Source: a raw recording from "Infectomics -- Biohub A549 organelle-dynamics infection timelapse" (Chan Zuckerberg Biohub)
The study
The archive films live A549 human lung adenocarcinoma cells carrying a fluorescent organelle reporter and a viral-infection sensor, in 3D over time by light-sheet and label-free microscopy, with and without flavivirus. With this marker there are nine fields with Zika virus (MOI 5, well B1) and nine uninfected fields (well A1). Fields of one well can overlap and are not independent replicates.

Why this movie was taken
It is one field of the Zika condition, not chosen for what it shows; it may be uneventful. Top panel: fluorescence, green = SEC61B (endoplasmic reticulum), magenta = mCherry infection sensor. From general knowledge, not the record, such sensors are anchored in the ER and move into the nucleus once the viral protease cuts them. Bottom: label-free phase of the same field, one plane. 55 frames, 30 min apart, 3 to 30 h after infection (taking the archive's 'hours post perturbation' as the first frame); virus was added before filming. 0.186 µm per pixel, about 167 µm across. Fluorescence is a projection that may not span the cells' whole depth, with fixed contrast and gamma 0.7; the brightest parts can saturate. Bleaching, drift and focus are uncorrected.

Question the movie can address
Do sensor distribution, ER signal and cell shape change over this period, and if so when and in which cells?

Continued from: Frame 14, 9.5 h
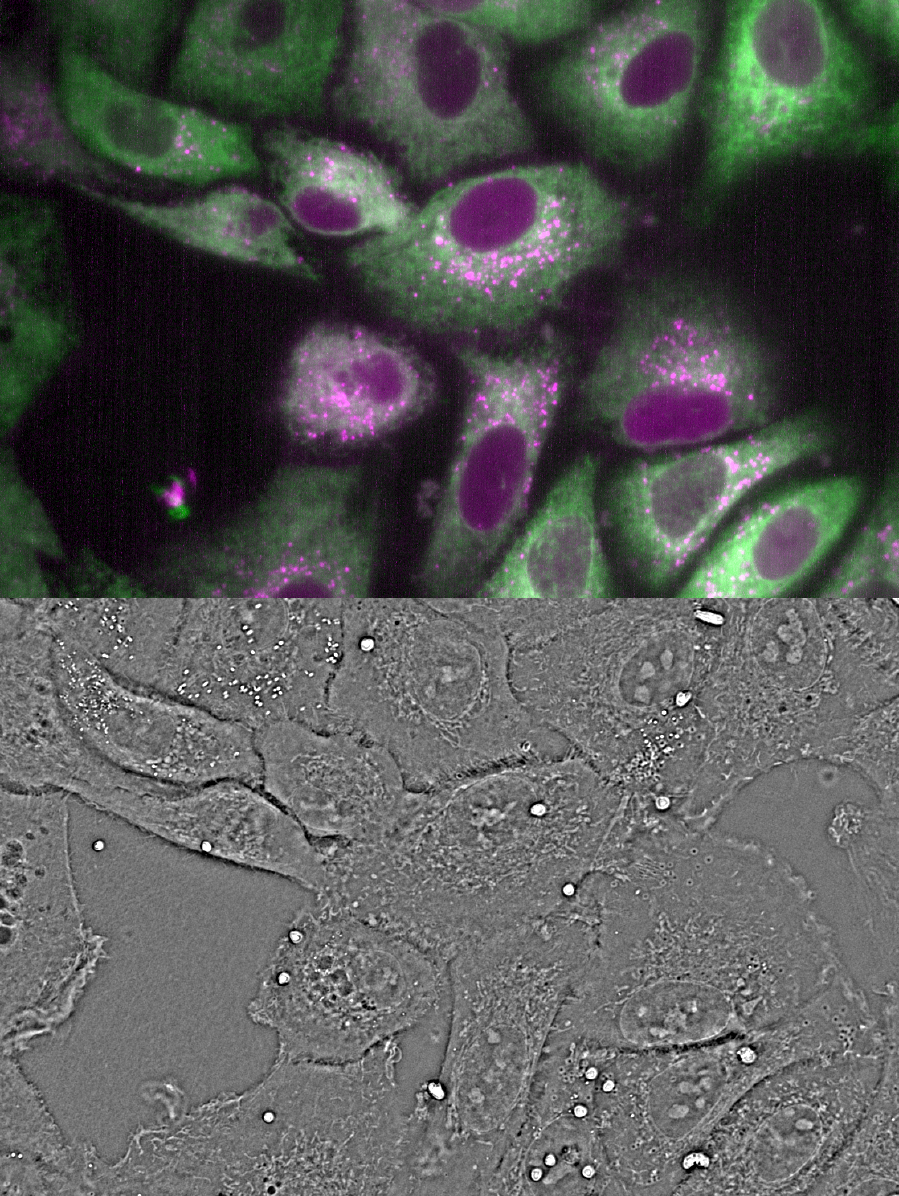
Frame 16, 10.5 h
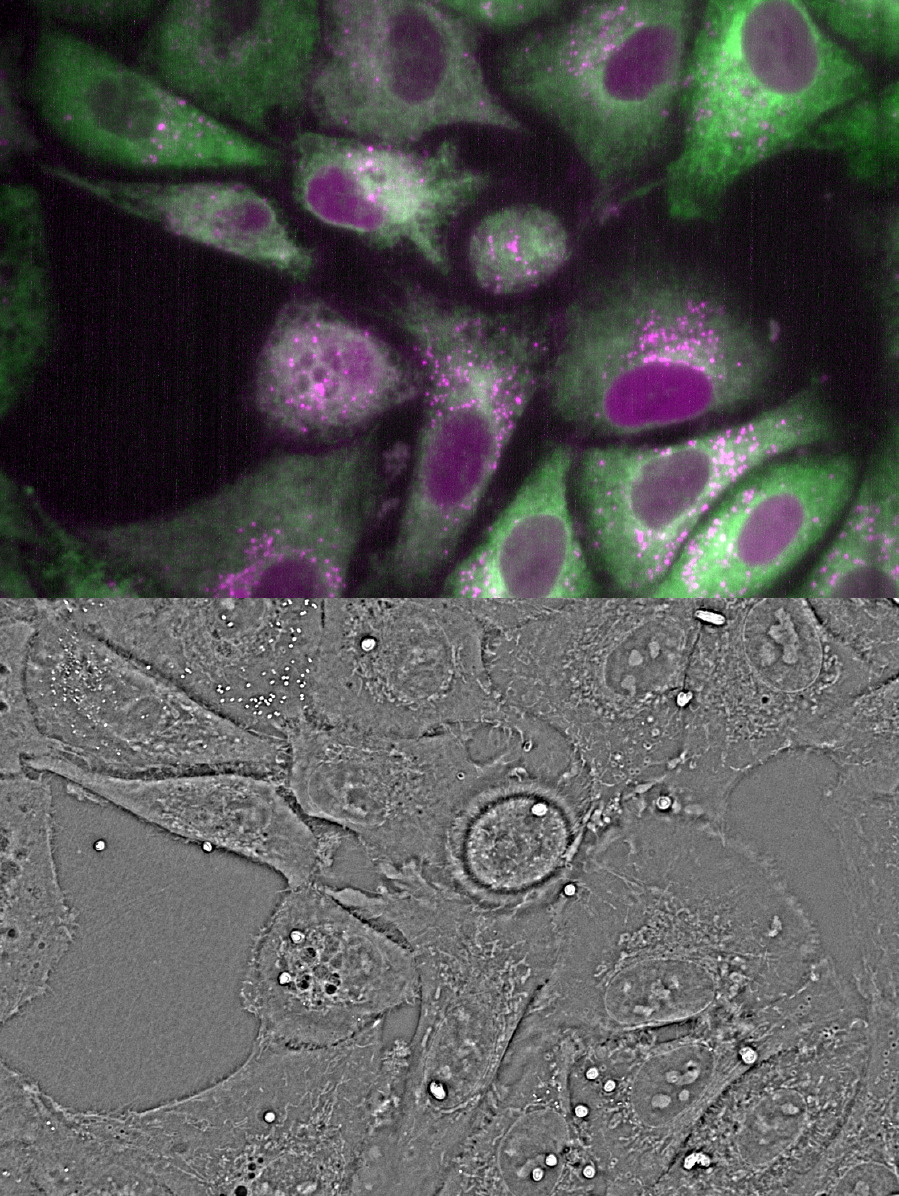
The central colony cell has entered mitosis, releasing its nuclear sensor. At 9.5 h sensor filled an intact oval nucleus. By 10 h, while the cell was still spread, that signal had vanished and SEC61B intruded into an irregular dark clearing, as expected when the envelope breaks down and soluble sensor dilutes into the cytoplasm around condensing chromosomes. By 10.5 h the cell is a sphere with a bright phase rim, its puncta retained inside. Envelope breakdown therefore came before full rounding; division is not yet seen. The loss shows that this nuclear sensor was mostly soluble, not chromatin-bound, and supports re-import as the source of the refilling in the earlier daughters.

The thicker daughter pushes ragged, ER-filled protrusions into the vacated space. Clear gaps in the vacuolated cell's SEC61B are sharper, but it remains adherent. Nuclear accumulation continues elsewhere: typical nuclear sensor now reaches 0.9 of the surrounding cytoplasm, against about 0.5 in uninfected cells, and a lower-group nucleus already exceeds its cytoplasm. The slender cell's paler nucleus is an exception, probably because ER lies over it or focus shifted.

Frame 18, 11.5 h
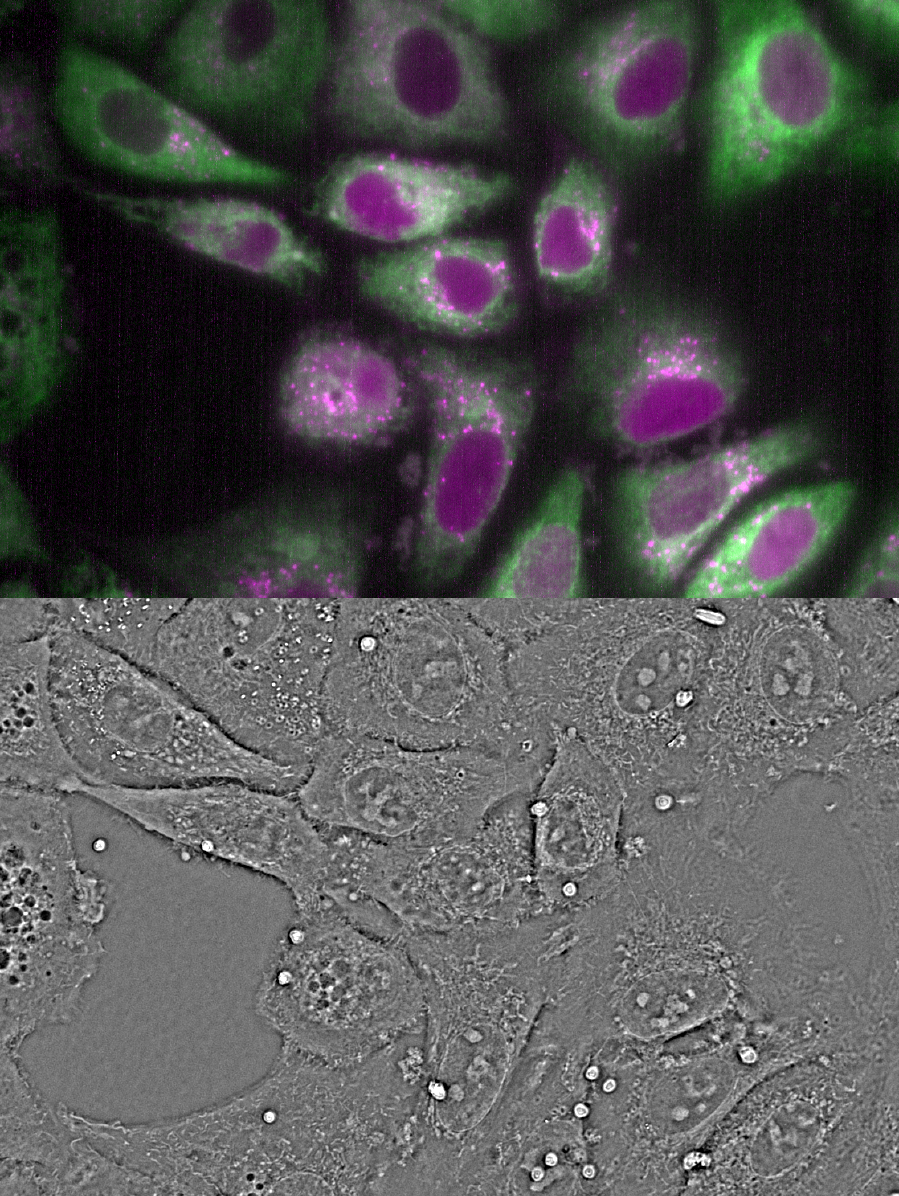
The central colony cell has completed division, and its daughters have re-imported the soluble sensor quickly. By 11 h the sphere has become two separate, already flattening cells, their new nuclei only faintly sensor-positive and ringed by inherited puncta. By 11.5 h both nuclei are strongly and evenly filled, with SEC61B around them. Following one lineage from filled nucleus through mitotic loss to refilling strongly supports import through rebuilt envelopes. Mitosis alone does not cause such filling, because uninfected daughters keep dark nuclei; the soluble pool was probably freed earlier by viral protease. Across the field, typical nuclear sensor now roughly equals that of the cytoplasm, about twice the uninfected ratio.

The thicker daughter of the earlier division withdraws its ragged protrusions into a smoother taper. The slender cell's nucleus has brightened, reversing its earlier paling, but thin lamellae fade at the same time, so a focus change may contribute.

The first vacuolated cell remains adherent, its vacuoles now looking smaller and more numerous. A neighbour across the gap also contains many vacuoles that exclude SEC61B, although drift has brought more of it into view. In other work Zika induces ER-derived vacuoles [PMC6971992], but uninfected A549 cells here carry similar dark vacuoles, so these need not be viral.

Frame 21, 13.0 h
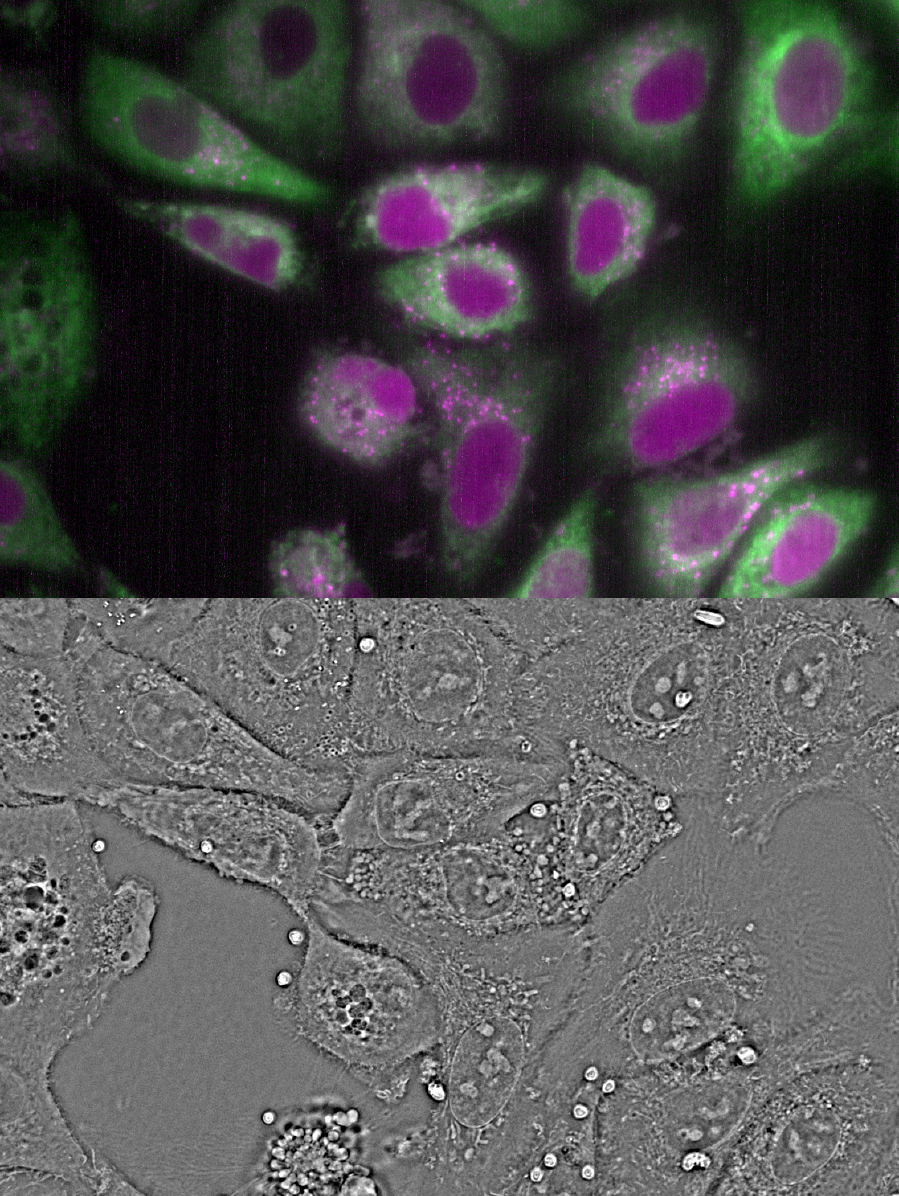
One exposed cell has abruptly collapsed, the first probable death in this field. The cell along the lower edge of the gap is still flat at 12.5 h. By 13 h it is a compact cluster of phase-bright blebs, its SEC61B and puncta drawn together and bare substrate left behind. The earlier mitotic cells rounded smoothly, so this dense blebbing fits apoptosis better. One death cannot be attributed to Zika, and a dying cell also appears in the uninfected well.

Most surviving nuclei now hold more sensor than their cytoplasm, a typical ratio of 1.1 against about 0.5 in uninfected cells. The first vacuolated cell's nucleus gains sensor steadily, from faint at 11.5 h to bright and round at 13 h, pressed to one side by the vacuoles as the cell contracts. The slender cell beside it also rises, its nucleus still a smooth oval. Neither rise accompanies a visible division, so post-mitotic refilling is a poor explanation, and contraction cannot explain a change shared by spread cells. Protease cleavage is the best account.

The central daughters keep filled nuclei, but by 12 h bead-like granules or small blebs line their margins. Uninfected daughters show similar beads, so this is not clear death.

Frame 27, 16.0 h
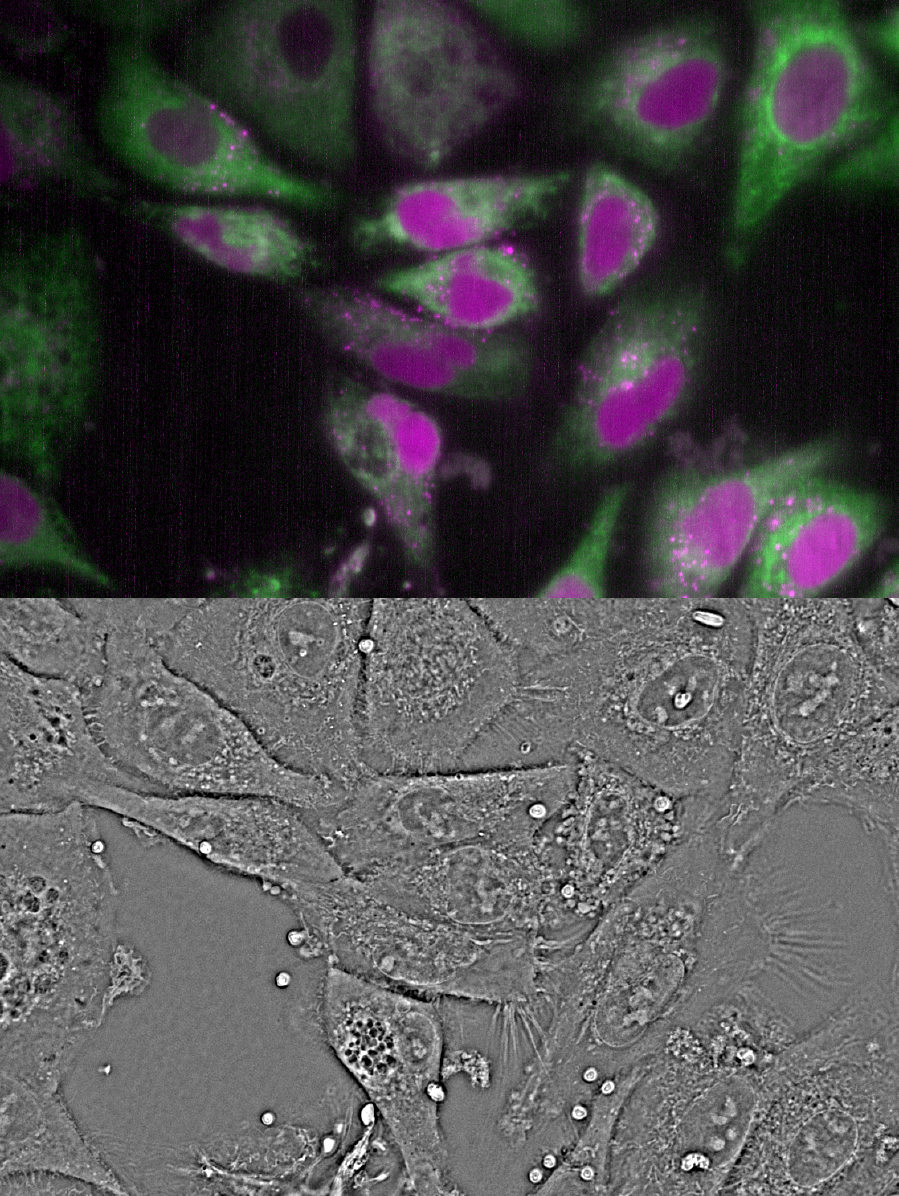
Another exposed cell, in the upper row of the colony, is entering mitosis. Sensor filled its oval nucleus at 15.5 h, but by 16 h that signal has dispersed, with SEC61B around a patchy clearing and granular phase texture replacing the nucleus while the cell is still spread. This repeats the central cell's sequence; division is not yet seen.

Elsewhere sensor keeps moving inward, to a typical nuclear ratio of 1.4 against about 0.5 in uninfected cells. The first vacuolated cell's nucleus brightens further and is dented as packed vacuoles displace SEC61B beside it. The slender cell, its neighbour, pulls its lower end off the substrate, leaving retraction fibres, and turns sideways beneath the central daughters. Its nucleus becomes two-lobed at 14.5 to 15 h, probably under cytoskeletal force, but keeps gaining sensor relative to cytoplasm.

The lower central daughter's nucleus turns heart-shaped beside a SEC61B-rich patch, an early sign of juxtanuclear ER. The bean-nucleus cell has withdrawn its fan by 14.5 h and is now elongated. The collapsed cell is now shredded remnants, confirming death. The central daughters keep filled nuclei and intact ER, so their marginal granules did not foreshadow prompt death.

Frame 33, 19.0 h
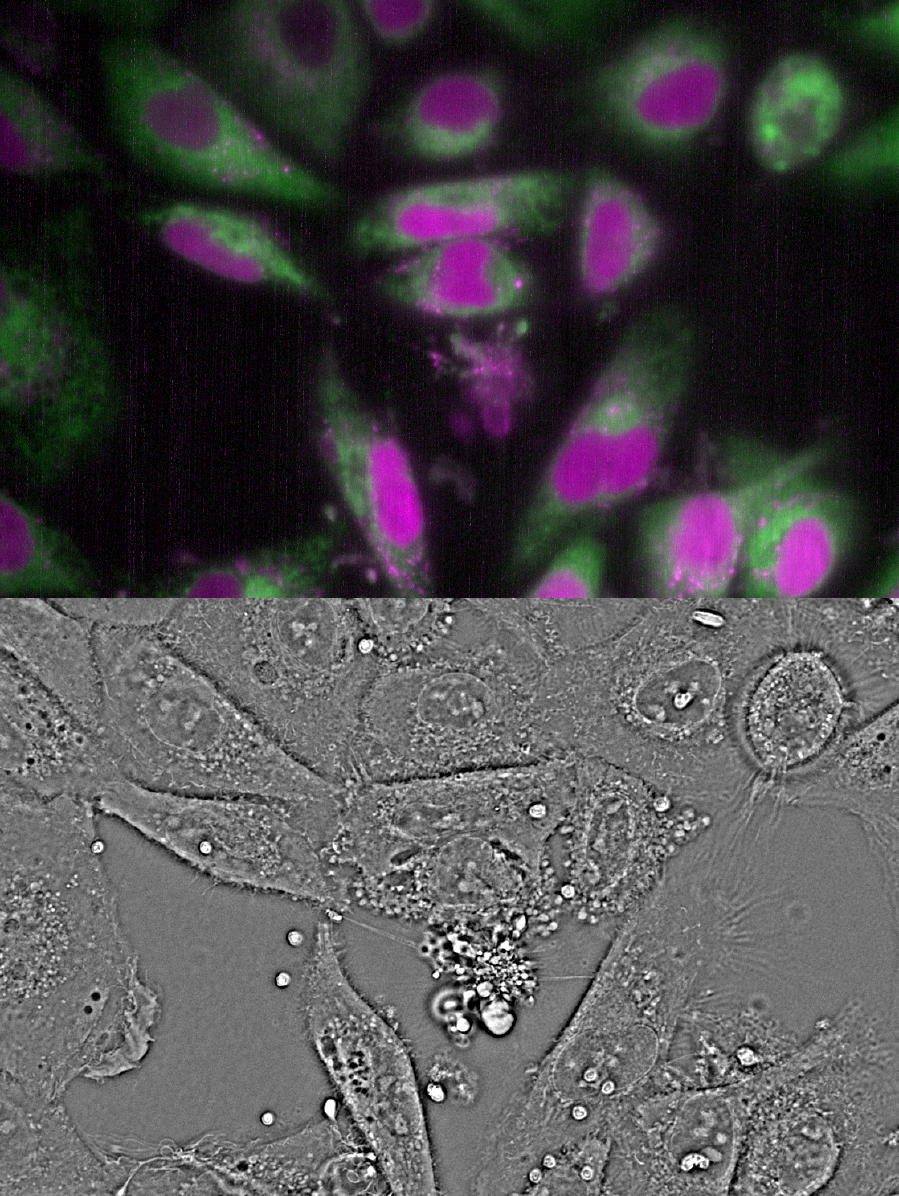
A second exposed cell dies, while juxtanuclear ER dents nuclei in two survivors. The slender cell, lying beneath the central daughters, is flat with an intact, sensor-filled nucleus at 17 h, but a cluster of blebs by 17.5 h. Rounded blebs hold diffuse sensor with little SEC61B, suggesting they carry nuclear or cytosolic contents; this abrupt fragmentation fits apoptosis, with cause unproven.

The lower central daughter and the bean-nucleus cell, across from the corpse, deepen kidney-shaped nuclei with SEC61B concentrated in each notch. In other work, Zika gathers ER into large perinuclear replication compartments [PMC10754076], so these are plausible infection signs, supported by nuclear sensor well above the uninfected level in both, though centrosomal crowding could also do this. By 19 h narrow phase-dark clefts also open between the lower central nucleus and its surrounding cytoplasm.

The upper-row cell divides by 16.5 h, and its daughters' nuclei refill by 17 to 17.5 h. The cell farther along that row loses nuclear sensor by 18.5 h and rounds by 19 h, probably entering mitosis, although its coarse SEC61B clumps are unusual and division is not yet seen.

Vacuoles recede in both vacuolated cells, so vacuolation is reversible here; the first keeps its bright nucleus.

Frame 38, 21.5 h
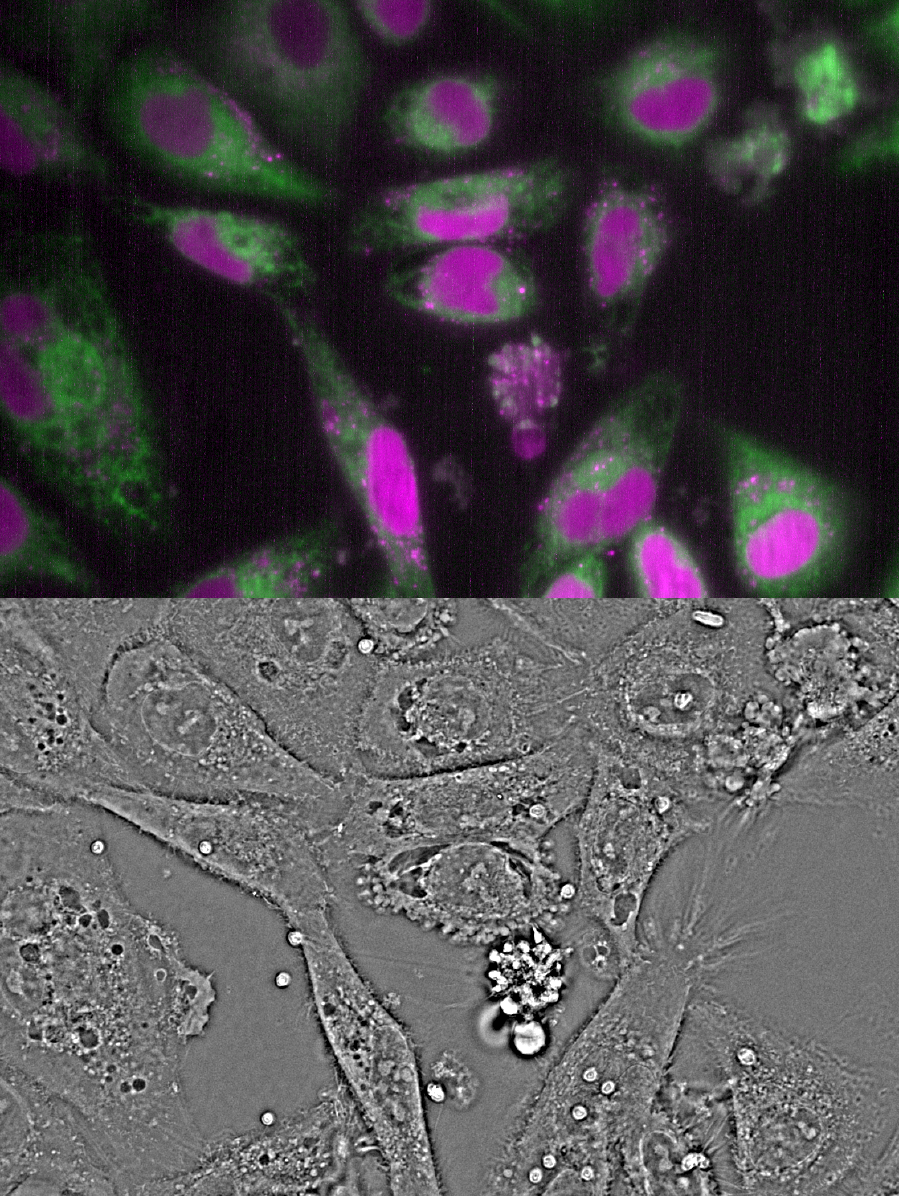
The rounded upper-row cell is separating after a prolonged mitosis. It stays round from 19 to 21 h, while earlier cells divided within about an hour of rounding. By 21.5 h it has become two unequal, heavily blebbing masses, one holding most of the SEC61B. This is most likely late cytokinesis with cortical blebbing, although no sensor-filled nucleus has yet re-formed and death during mitosis is not excluded. Zika disturbs mitosis in other work [PMC5180086], but light stress could too.

Juxtanuclear ER indentation spreads. The lower central daughter keeps its notch, while the clefts around its nucleus widen. Above it, the thicker daughter of the 7.5 h division has a narrowed nucleus beside an ER mass and new vacuoles at both ends. The bean-nucleus cell's nucleus becomes deeply cleft. The blebbing cell's upper-row neighbour and the small colony cell also develop dents, and dark spaces open beside the latter's nucleus. The vacuolated cell across the gap now shows two nuclear profiles around a ring of ER, a shape like the toroidal Zika compartment described elsewhere [PMC13517270], though an uninfected binucleate cell also holds ER between its nuclei. Nuclear sensor is high throughout, at a typical ratio of 1.8 against about 0.5 without virus, which strengthens the case for replication.

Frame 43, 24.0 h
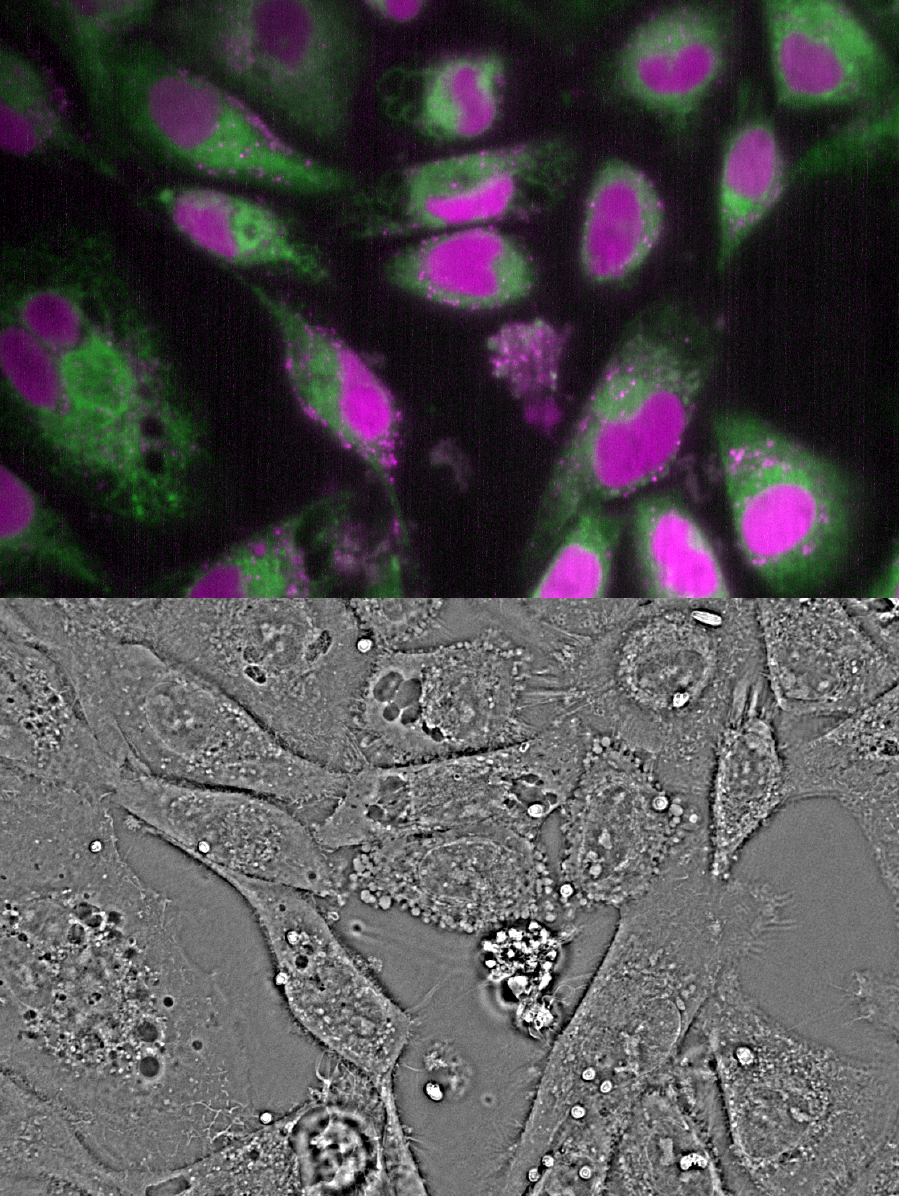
The upper-row cell has completed division. By 22 h both blebbing masses are smoother and one is tapering. By 22.5 h sensor has refilled a nucleus in each, and by 24 h both are spread, with SEC61B throughout their cytoplasm, so the blebbing was transient cortical contraction. About 2.5 to 3 h from rounding to division is slow beside its neighbours, perhaps from infection or light stress.

Juxtanuclear ER still indents nuclei, but the shapes are dynamic. The bean-nucleus cell's deep cleft relaxes to a broad notch by 22.5 h, while the small colony cell's nucleus pinches toward an hourglass and large SEC61B-rimmed vacuoles swell at its side. The clefts around the lower central nucleus instead close by about 24 h. The first vacuolated cell, left of the corpse, shortens and gathers ER against its nucleus. Nuclear sensor remains far above the uninfected level, so replication-associated remodelling is a reasonable reading, though nothing here marks the ER masses as viral.

At the field's lower edge, near the remnants of the first corpse, a cluster of large blebs by 23 h becomes a phase-bright rounded body by 24 h with sensor granules and little SEC61B, possibly a third dying cell or displaced remnants.

